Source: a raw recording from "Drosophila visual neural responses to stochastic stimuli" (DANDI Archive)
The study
The authors alter ion channel expression in single cell types of the fly's motion-detection circuit and ask how the timing of excitatory and inhibitory inputs to the direction-selective T4 and T5 cells relates to speed tuning. Tm3 is one of the excitatory inputs to T4 (light edges).

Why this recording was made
It is one of many, made to measure the visual responses of individual cell types with and without a manipulation; other Tm3 files are controls, slowpoke RNAi or NaChBac flies. Here a living female overexpresses the potassium channel slowpoke in Tm3. One panel shows two-photon fluorescence (930 nm excitation) of GCaMP6f in Tm3, brighter as calcium rises. Which part of the cells is in view is not stated. The session used visual stimuli, but what was shown in this clip and when is not stored. The clip is an excerpt (raw frames 2535-3314 of 11577), 4 raw frames averaged per movie frame, about 0.31 s apart, 0 to 59.69 s, assuming the stated 13 Hz (the series header says 3 Hz, taken to be an error). Averaging hides faster changes. Frames appear already motion-corrected, which can leave black margins and jumps; bleaching is uncorrected. Smoothing is 1 px, contrast fixed, scale and orientation unknown. Horizontal stripes or uniform background flicker are probably stray stimulus light. Nobody chose the clip for its content; it may be uneventful.

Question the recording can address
Does Tm3 fluorescence change during the minute, and if so where, when, and together or separately across the field?

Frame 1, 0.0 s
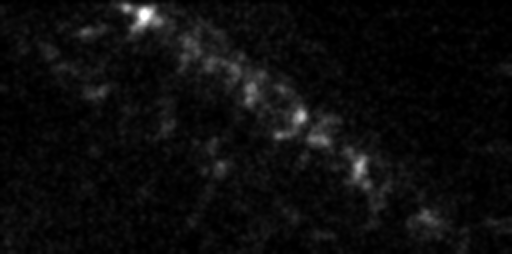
Tm3 neurons repeat across the fly's visual map, each carrying signals from roughly one neighbourhood of the eye. From other work, their arbors in the outer medulla receive strong input from L1, respond to brightening, and excite T4 dendrites in medulla layer 10; their axons continue to the lobula. Calcium entering through voltage-gated channels as Tm3 depolarises binds GCaMP6f, so fluorescence is a slow, indirect readout of voltage and of the calcium that drives transmitter release. Slowpoke is a calcium-activated potassium channel: extra copies should let outward potassium current repolarise Tm3 sooner, probably shortening or shrinking its responses. The experiment tests such timing changes; this clip, lacking a control and a stimulus record, can show only whether and where calcium changes.

At the start, Tm3 processes form a patchy oblique band of bright swellings, with fainter, sparser patches running roughly alongside. This fits arbors or terminals lined up in a neuropil layer, probably with neighbouring columns side by side, though the layer cannot be identified and patches cannot be assigned to single cells. One swelling at the band's end is brightest, but a single frame cannot separate high calcium from more indicator or denser membrane. I therefore treat this as a reference state, not proven rest.

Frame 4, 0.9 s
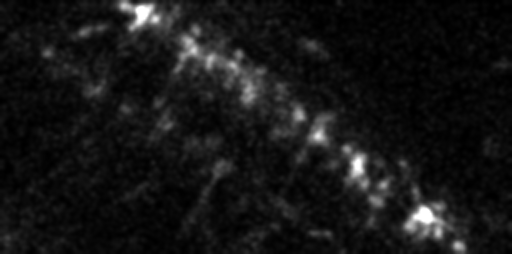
Tm3 calcium probably rises across much of the band, by very different amounts from place to place. The cluster at the end opposite the initially brightest swelling is dim at first, has nearly doubled by 0.6 s, then jumps within one averaged frame to about five times its starting signal, rivalling that swelling. Its neighbour along the band and the initially brightest swelling also brighten, while one mid-band swelling gains nothing. Such unevenness on a still-dark background argues against stray light. If Tm3 is responding to a stimulus, neighbourhoods of the visual map are probably being depolarised unequally, opening voltage-gated calcium channels faster than extra slowpoke can repolarise the membrane.

Thin neurites leaving the band at an angle also brighten, as expected for columnar processes crossing layers that share the calcium rise, though a small shift in focus could add to this. With no stimulus record, the cause remains open; a fall in the next frames would favour a transient.

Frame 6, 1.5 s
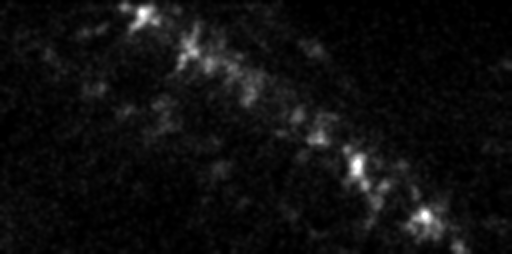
Tm3 calcium now probably starts to fall after a peak lasting under a second, as a transient would. The decline is not simultaneous with the first peak: at 1.2 s the end cluster is still bright, while its elongated neighbour, the mid-band swelling nearest it and a branched arbor nearer the other end brighten further, and other mid-band swellings are already dimming. By 1.5 s nearly all dim together, the end cluster shrinking to a small bright core while the elongated swelling keeps more of its signal. The cluster is still about three times as bright as at the start, so its transient is not yet over.

As Tm3 repolarises, voltage-gated calcium channels close, and pumps and buffers clear calcium; GCaMP6f, which releases calcium over tenths of a second (PMC5138832), follows. Calcium entry also engages slowpoke, so the extra channels could hasten this, but without a control the fall cannot be credited to them. The thin oblique neurites fade too, so calcium may drop along the processes, though tissue slipping slightly out of focus would look similar. A repeat of the same pattern would favour calcium.

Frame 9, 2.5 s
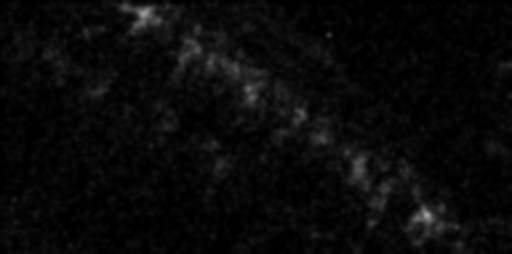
Tm3 calcium probably keeps falling, most steeply where it had stayed highest. The elongated swelling, which had held its signal best, fades in steps through 1.8 and 2.2 s until it is about as dim as the mid-band patches. The end cluster halves overall, with a small rebound at 2.2 s, and keeps a visible core well above its starting level. The mid-band swelling nearest the elongated one also loses more than half, while those farther off lose only about a quarter.

Bleaching or a change in stray light would not readily dim neighbouring swellings so unequally. Some oblique neurites also stay visible at 2.2 s as the elongated swelling fades, which weakens a simple focus explanation without excluding it. A fall lasting about a second is slower than GCaMP6f usually needs, so depolarisation is probably waning gradually, or calcium is being cleared slowly from these compartments. Extra slowpoke evidently does not make the whole signal end abruptly, but whether it shortens the decline cannot be judged here.

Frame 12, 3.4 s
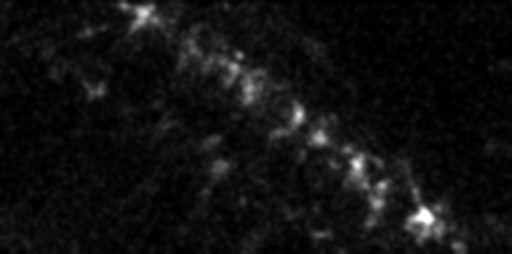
Tm3 calcium rises again across the band, with a lead that repeats the first transient. At 2.8 s most swellings are at their dimmest. By 3.1 s the end cluster has jumped to a bright core, while its elongated neighbour and the nearby mid-band swellings rise less. They keep brightening to 3.4 s, along with the small swellings beside the end cluster and the arbor at the far end. The cluster's core looks nearly clipped by the display, so its apparent plateau may be false.

About 2.2 s separates the two fast rises. This repeat favours calcium, as my earlier note proposed, and probably reflects a recurring brightening that reaches neighbourhoods of the visual map at different times or strengths. Spontaneous activity remains possible. Tm3 can evidently be re-excited soon after the decline despite extra slowpoke. The oblique neurite joining the end cluster also sharpens, so calcium may rise along it, though some focus change is not excluded.

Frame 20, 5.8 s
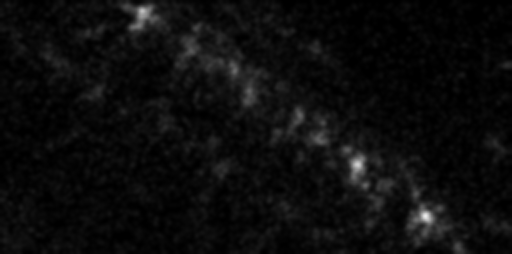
Tm3 calcium probably declines overall, unevenly across the band. By 5.8 s the end cluster has shrunk to a small core, and the mid-band swellings and the small branched swellings beside the elongated one are faint. The elongated swelling keeps more signal. Local differences in depolarisation or calcium clearance could produce this.

The decline is interrupted. Tm3 processes dim by 3.7 s, then nearly all brighten together at 4.6 s, including sparse patches off the band, and drop again by 4.9 s. The gain is unequal: the branched and elongated swellings rise by roughly 70-80%, the cluster by about a quarter and two mid-band swellings by only about an eighth. The arbors keep their outlines, and faint patches lying well away from the band barely change. A brief shared excitation is therefore more likely than a change in illumination, although a small movement in depth cannot be excluded. No comparable band-wide jump is seen at 5.5 s, about when a 2.2 s rhythm would have repeated, though the cluster alone is slightly brighter there. Neither the flash nor the fading shows what extra slowpoke does.

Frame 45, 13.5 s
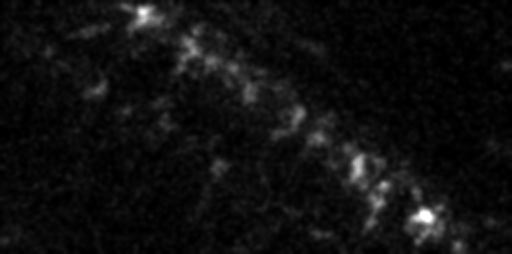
Excitation now moves away from the end cluster and later returns to it. The cluster drops to a low, steady level by about 6.5 s and stays there until 11.1 s, while from 7.1 s the initially brightest swelling, two mid-band swellings and several off-band patches are brighter. The mid-band then fades first; the initially brightest swelling stays active to about 9 s. Signal falls across the band to a low at 11.1 s. By 11.7 s the cluster is strongly bright again with the elongated swelling and the small branched swellings between them, whereas most of the mid-band gains little. At 13.5 s the cluster remains bright as the far-end arbor and its neighbouring arbor recover.

These opposite changes are the best evidence so far for local calcium: stray light or bleaching cannot produce them, though a tilted shift in focus could contribute. Excitation is probably reaching separate neighbourhoods of the visual map in turn, as a spatially varying stimulus would do. The cluster, active for about five seconds after 0.9 s, has now been quiet for about five, so its real rhythm may be much slower than the 2.2 s interval. At 7.1 s a thin neurite runs from a mid-band swelling toward the off-band patches, so these may be arbors of the same columns in another layer.

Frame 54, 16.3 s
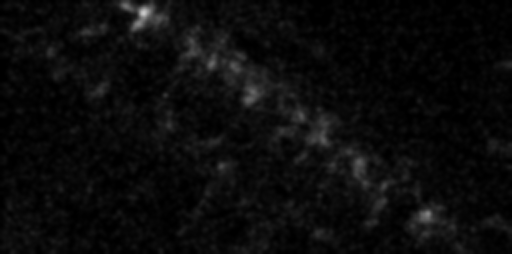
Excitation of the cluster's half of the band now ends, the cluster and its neighbours falling nearly together. After a dip at 15.4 s, when the cluster and branched swellings fade while the elongated swelling, mid-band and opposite end brighten, the cluster recovers at 15.7 s. It then loses over half its signal by 16.3 s, as does the elongated swelling. The initially brightest swelling loses much less and remains the brightest structure; the far-end arbor fades too.

The opposite changes at 15.4 s favour local calcium over focus. The cluster's active period, from about 11.4 to 16 s, lasted nearly five seconds, like the one from 0.9 to about 6 s, with about five quiet seconds between. That suggests a drive repeating roughly every 10 s, within which input fluctuates faster. A stimulus could cause this, but it is unproven.

A dip at 14.2 s and a band-wide brightening at 14.5 s resemble the 4.6 s flash: most arbors gain together, by unequal amounts and without visible change in sharpness. Shared excitation is likely, though some focus change remains possible.

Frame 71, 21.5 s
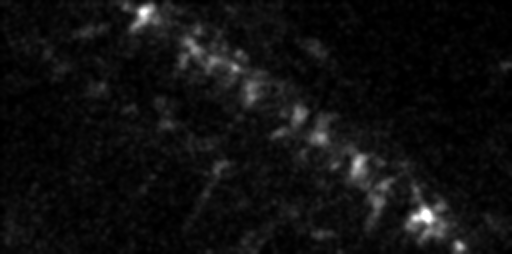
Tm3 excitation probably shifts from one end of the band to the other. At 17.2 s the initially brightest swelling and the off-band patches nearest it are strongly bright, and the elongated swelling gains too, while the end cluster dims further. The initially brightest swelling weakens by 18.2 s, peaks again at 19.7 s and falls by 20.6 s; through all this the cluster stays weak. By 21.5 s the cluster is intensely bright, joined by a small swelling just beyond it, the branched swellings and the elongated one, as the nearby off-band patches stay faint.

The off-band patches rising with the band's adjacent end fits my guess that both belong to the same columns, so depolarisation would raise calcium in two layers. The cluster's oblique neurite and other fine processes also sharpen at 21.5 s, so focus may exaggerate the jump; still, the elongated swelling and the cluster moving oppositely at 17.2 s favours local calcium. Despite extra slowpoke, the cluster can still respond strongly after several quiet seconds.

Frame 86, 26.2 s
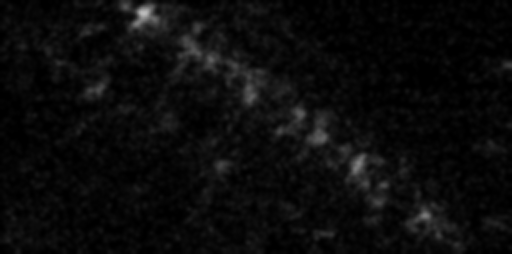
Tm3 calcium in the end cluster stays high for about four seconds, then falls sharply, while its neighbour follows a different course. The cluster dims somewhat by 24.0 s, recovers at 24.6 s, and between 25.2 and 26.2 s shrinks to a weak core. The elongated swelling instead dips at 22.2–23.1 s, regains its signal by 24.0 s while the cluster is still lower, and fades by 26.2 s. The small swelling beyond the cluster weakens earlier.

This outlasts GCaMP6f's usual decay, so calcium entry was probably sustained or renewed by repeated excitation that this sampling blurs together. Extra slowpoke therefore does not prevent prolonged elevation, though its size and duration cannot be compared with normal Tm3. The 24.6 s brightening also reaches the opposite end, so focus or shared excitation may contribute. At 26.2 s that end and a nearby off-band patch keep their signal as the cluster collapses, favouring a local fall in drive over uniform dimming.

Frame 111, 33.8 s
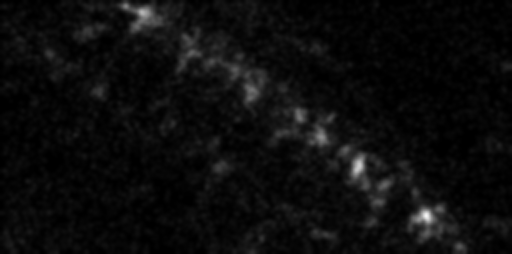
Tm3 excitation again moves to the initially brightest swelling's half of the band and then to the end cluster. At 26.8 s that swelling and an off-band patch near it more than double or nearly do so, with a mid-band swelling, while the cluster is weak. Activity then shifts among neighbours: the mid-band swelling stays strong to 28 s, and at 28.9 s the far-end arbor and the arbor beside it flare together with the off-band patch facing them. After a band-wide low at 30.2 s the initially brightest swelling rises once more to 30.8 s. The cluster doubles at 31.1 s as that swelling falls, and is intense by 31.4 s, yet the elongated swelling and the nearest mid-band swelling stay moderate until they jump at 32.9 s, then remain fairly bright to 33.8 s.

This late rise points to delayed or weaker drive of the elongated swelling on this occasion, as when brightening reaches neighbouring parts of the visual map in turn. Cluster onsets near 1, 11.5, 21 and 31 s, with the opposite end active between, suggest a cycle of about 10 s, perhaps a repeating stimulus. A rise near 41 s would support this. Rhythmic focus drift is less likely, because the two ends move oppositely.

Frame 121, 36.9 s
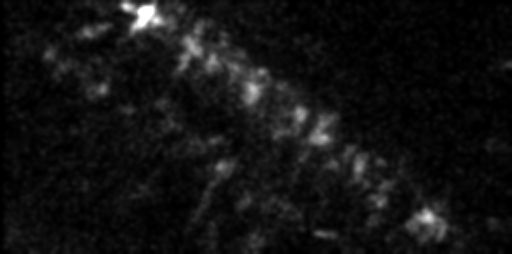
Tm3 excitation moves back to the initially brightest swelling's end, as the proposed 9–10 s cycle would predict. The end cluster fades by 35.4 s and is weak at 36.0 s, while the elongated swelling again fades later. The opposite swelling then jumps at 36.3 s, with the cluster still weak, and reaches the display limit by 36.9 s. This end was also strongly active near 17 and 27 s, so a repeating stimulus becomes more likely, though it is still unproven.

The wave is not a simple sweep along the band: a mid-band swelling rises at 36.3 s, but the branched far-end arbor lying between it and the bright end brightens only by 36.9 s. Neighbouring columns are probably driven in a patterned order. Off-band patches rise too, and one sends a neurite away from the band, fitting columnar processes that cross layers. The cluster's partial recovery at 36.9 s, with a broader outline, may be partly focus, as may the band-wide brightening at 34.8 s.

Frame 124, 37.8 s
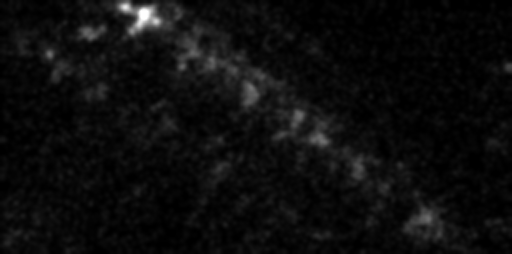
Tm3 calcium peaks around the initially brightest swelling and then begins to fall there too, while it wanes along the rest of the band. That swelling is strongest at 37.2 s; by 37.8 s it has lost about a third of its signal and most of its saturated core, and clipping means the true fall is probably larger. It still outshines everything else. The mid-band swellings, elongated swelling and end cluster dim, most clearly in the last step for the mid-band. The cluster's partial recovery at 36.9 s was therefore brief.

The off-band patch nearest the bright end strengthens at 37.2 s, holds at 37.5 s and then fades with that end, while the patch with the outgoing neurite is already fading by 37.5 s. This again pairs off-band patches with their adjacent stretch of the band, as expected if one column's arbors in two layers share depolarisation. Excitation is probably still reaching that neighbourhood, though less strongly. The final dimming is nearly band-wide, so focus may contribute, but it cannot easily explain the earlier opposite changes in the off-band patches.

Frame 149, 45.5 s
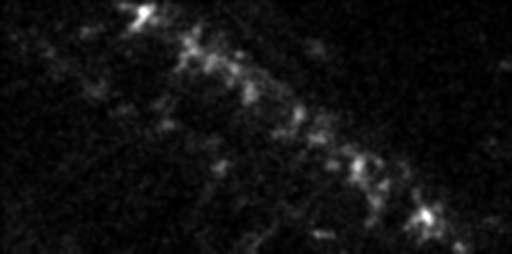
Tm3 excitation returns to the end cluster at 40.9 s, when a 10 s cycle predicts it. The cluster is faint at 39.1 s, more than doubles in one averaged step to 40.9 s, and is still strong at 41.2 s. The active period is weaker and more broken than earlier ones: the cluster sinks to a low but not fully quiet level from 41.5 to 42.8 s, flares at 43.4 s, sags at 44.3-44.9 s and becomes intense at 45.2-45.5 s. Input during the active phase therefore probably fluctuates strongly.

The elongated swelling broadly follows, and at 43.4 s it flares even more than the cluster. The initially brightest swelling peaks with the whole band at 40.9 s, then fades by 43.1 s, while the cluster brightens again at 43.4 s with much less gain at that end. These unequal changes again favour local calcium over bleaching or stray light.

At 45.5 s both ends, the mid-band and several off-band patches brighten together. As at 4.6 s, a shared excitation is likely, though a small focus change could add; the cluster had already doubled at 45.2 s. Extra slowpoke still permits such recovery, but its effect on timing remains unmeasured.

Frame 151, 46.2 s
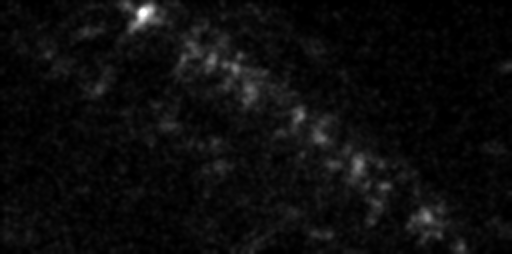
Tm3 calcium probably falls abruptly in the end cluster while the initially brightest swelling stays active. The cluster is still intense at 45.8 s, then loses about half its signal by 46.2 s, and the elongated and branched swellings beside it dim in the same step. The cluster keeps much of its outline, suggesting less calcium in the same arbor, though a band-wide dimming means focus could contribute a little. The fall comes about five seconds after the rise at 40.9 s, matching the length of the earlier active periods.

The opposite swelling loses little, although clipping could hide a modest fall. The off-band patch nearest it loses little after 45.5 s, while one farther along has faded by 45.8 s, again fitting shared drive within columns. Such a quick drop is near GCaMP6f's own decay speed, so excitation of the cluster may have ended suddenly. Earlier active periods ended about as fast, near 16, 26 and 35.5 s. Extra slowpoke could speed repolarisation, but the regular timing suggests that the input stops, and only a comparison with normal Tm3 could show what the channel adds.

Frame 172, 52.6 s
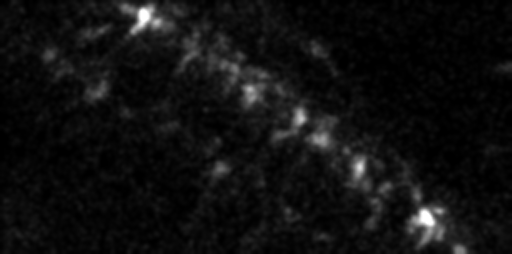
Tm3 calcium settles at a low level in the cluster's half of the band for about four seconds, then returns there on the 10 s schedule. The cluster reaches its floor by 46.5 s and stays there to 50.5 s, so its excitation did end near 46 s. The initially brightest swelling remains active meanwhile, peaking at 47.7 s with an off-band patch near it and waning by 50 s.

The cluster starts to rise at 50.8 s, about 10 s after its 40.9 s rise. At 51.1 s the whole band brightens sharply, the cluster, both far-end arbors and the mid-band together. By 51.7 s the cluster is bright again while the initially brightest swelling stays subdued, which favours local calcium entry over focus. The elongated swelling rises moderately with the cluster.

At 52.6 s both ends, the mid-band and several off-band patches are bright together. A shared excitation added to the cluster's own is likely, though some focus change remains possible. The 10 s cycle is now well supported for the cluster. Extra slowpoke evidently leaves Tm3 able to recover strongly.

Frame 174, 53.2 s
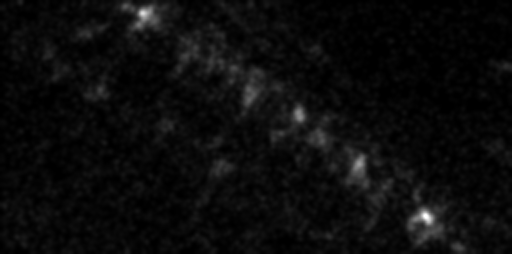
Tm3 signal falls along nearly the whole band within 0.6 s, by about 25-50%, so a shared loss of excitation or a small focus change must be involved. Both ends, the mid-band and most off-band patches dim in step, without the opposite changes between ends that marked local calcium earlier.

The elongated swelling looks a little wedge-shaped and the branched swellings merge into a faint streak as they dim, but the overall pattern of these arbors is no more altered than in many other frames of similar brightness. Fainter side branches are expected to drop below visibility first as calcium leaves. The images therefore do not show that the tissue moved to another depth, nor do they exclude it.

The dimming is uneven: one mid-band swelling loses about a third of its signal while its neighbour toward the elongated swelling halves, so some local difference in calcium may be present. The cluster's core stays bright, so its excitation has probably not ended. Because the fall is shared and its cause unsettled, it is no evidence of slowpoke hastening repolarisation.

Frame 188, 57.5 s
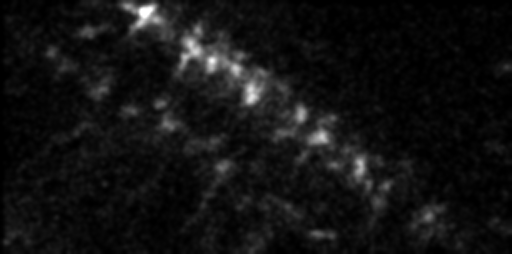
Tm3 excitation probably passes again from the end cluster to the opposite half of the band. The cluster and elongated swelling are strong at 53.8 s and, after a shared dip at 54.5 s, again at 55.1-55.7 s, supporting my view that the cluster's excitation had not ended at 53.2 s. By 56.0 s the cluster has weakened and by 56.3 s it is near its floor, as the initially brightest swelling and the far-end arbor gain. Nearly everything is dim at 56.9 s; by 57.5 s the initially brightest swelling, the far-end arbor and its mid-band neighbours are intense, but the cluster barely recovers.

Off-band patches and fine neurites also brighten at 57.5 s, so focus could magnify this jump, yet the silent cluster points to local calcium entry. The cluster's active period again lasted about five seconds, from 50.8 to about 56 s, and the opposite end was also active near 7, 17, 27, 36.5 and 45-48 s. The 10 s cycle therefore holds across the minute, with the two ends favoured in opposite halves. A repeating stimulus is the likeliest cause, but extra slowpoke's effect remains untested.

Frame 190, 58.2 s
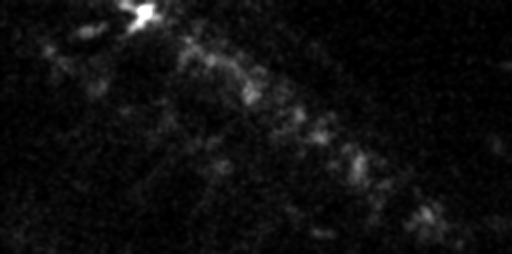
Tm3 excitation probably narrows to the initially brightest swelling's neighbourhood as calcium falls in the adjacent arbors. That swelling's saturated area more than doubles from 57.5 to 57.8 s and holds at 58.2 s, and the off-band patch nearest it strengthens, while the far-end arbor and its mid-band neighbours lose about half their brightness. The off-band patch facing those arbors fades with them, also by about half. This repeats the pattern near 37 s, and again fits arbors of one column sharing depolarisation across two layers.

The far-end arbor already dims at 57.8 s while the initially brightest swelling rises, which favours falling calcium over focus. By 58.2 s its fine branches and the oblique neurites fade, as they would with less calcium or a slight change of focus. The end cluster holds its modest signal and broadens slightly, so the decline is not uniform. Such a brief peak in the far-end arbor could reflect short-lived input, a passing focus change or faster repolarisation through slowpoke; these cannot be separated here.

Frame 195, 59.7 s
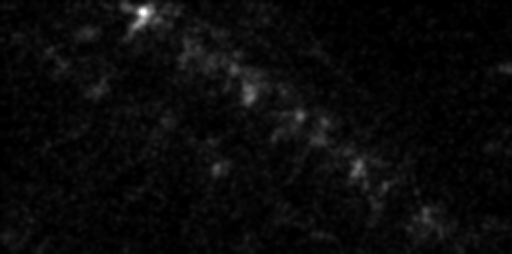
Tm3 excitation now probably wanes around the initially brightest swelling too, after one more peak. It dips with the whole band at 58.5 s, recovers fully by 59.1 s, when it is large and saturated, then halves to a small core by 59.7 s. The far-end arbor and end cluster fade overall, while the nearest large mid-band swelling and the elongated one lose less. The dip and rebound could be shared excitation or focus; the single-ended peak at 59.1 s, with most arbors staying low, is better explained by local calcium.

The off-band patch nearest the bright end weakens by 59.1 s, before its partner, but another patch on the same side peaks with that swelling. One frame does not overturn the pairing seen through the minute: patches near this end follow it and not the cluster, as columnar arbors in two layers should. They may still clear calcium differently, or include other cells.

Over the minute, Tm3 calcium rose and fell locally, the two ends favoured in opposite halves of a roughly 10 s cycle, with faster fluctuations shared along the band. Tm3 remains excitable despite extra slowpoke, but any effect on timing needs controls and the stimulus record.

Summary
Each Tm3 neuron carries brightening signals from its part of the fly's visual map. From other work, L1 input reaches T4 through Tm3 (PMC5435463); depolarised Tm3 admits calcium through voltage-gated channels and excites T4. Extra slowpoke should return the membrane to rest sooner.

Here Tm3 arbors form a band, probably of neighbouring columns within one neuropil layer. The end cluster is active in six periods of about five seconds, starting near 0.9, 11.4, 21.2, 31.1, 40.9 and 50.8 s, each followed by about five quiet seconds. Its typical signal is about 2.5 times higher when active. The period starting at 40.9 s is weaker and more broken. The initially brightest swelling at the other end, or its neighbours, is most active in the opposite halves, near 7, 17, 27, 36.5, 45–48 and 57.5 s, though less cleanly. Faster rises and falls shared along the band, such as at 4.6, 14.5, 45.5 and 51.1 s, ride on this cycle. Tm3 remained excitable to the end.

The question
Yes, as far as where and when. Tm3 fluorescence clearly changes, and the two ends of the band often change separately. Between 16.3 and 16.9 s the initially brightest swelling doubles while the cluster stays weak; at 31.1 s the cluster doubles while that swelling falls. Neither bleaching nor uniform stray light explains this. Faster fluctuations are largely shared across the field. They leave arbor outlines about as sharp, and faint patches away from the band do not follow them, so shared excitation is likelier than a change in laser or stray light, but small movements in depth are not excluded. Display clipping and averaging hide true peaks and fast timing. Three other flies of the dataset, one a control without channel manipulation and two with extra slowpoke, show the same 10 s cycle. It is therefore very probably imposed by the visual stimulus and not created by slowpoke. What was shown, and what extra slowpoke changes, cannot be told from this clip.

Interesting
1. The ends favour opposite halves of a 10 s cycle. A stimulus with roughly five-second phases probably drives different visual neighbourhoods in turn; opposite response signs at the two ends are another possibility. High confidence in the cycle, moderate in a stimulus origin of the alternation. Align the full recording with the stimulus, map receptive fields, and record in darkness with a calcium-insensitive marker to reveal focus drift.

2. The elongated swelling usually changes with the cluster to within one averaged frame, but lags by more than a second after 31.1 s, and flares more than the cluster at 43.4 s. Inputs to these neighbours probably differ from cycle to cycle, as fluctuating local contrast would produce, rather than one arbor clearing calcium slowly. Moderate confidence. Label single Tm3 cells and present edges moving in opposite directions.

3. Off-band patches follow the stretch of band facing them: those near the initially brightest swelling track it and not the cluster, and another tracks the neighbouring arbors (28.9, 58.2 s). Arbors of the same columns in two layers probably share depolarisation, though at 59.1 s one patch fades before its partner. Moderate confidence. Trace sparsely labelled Tm3 cells and image voltage and calcium in both layers.

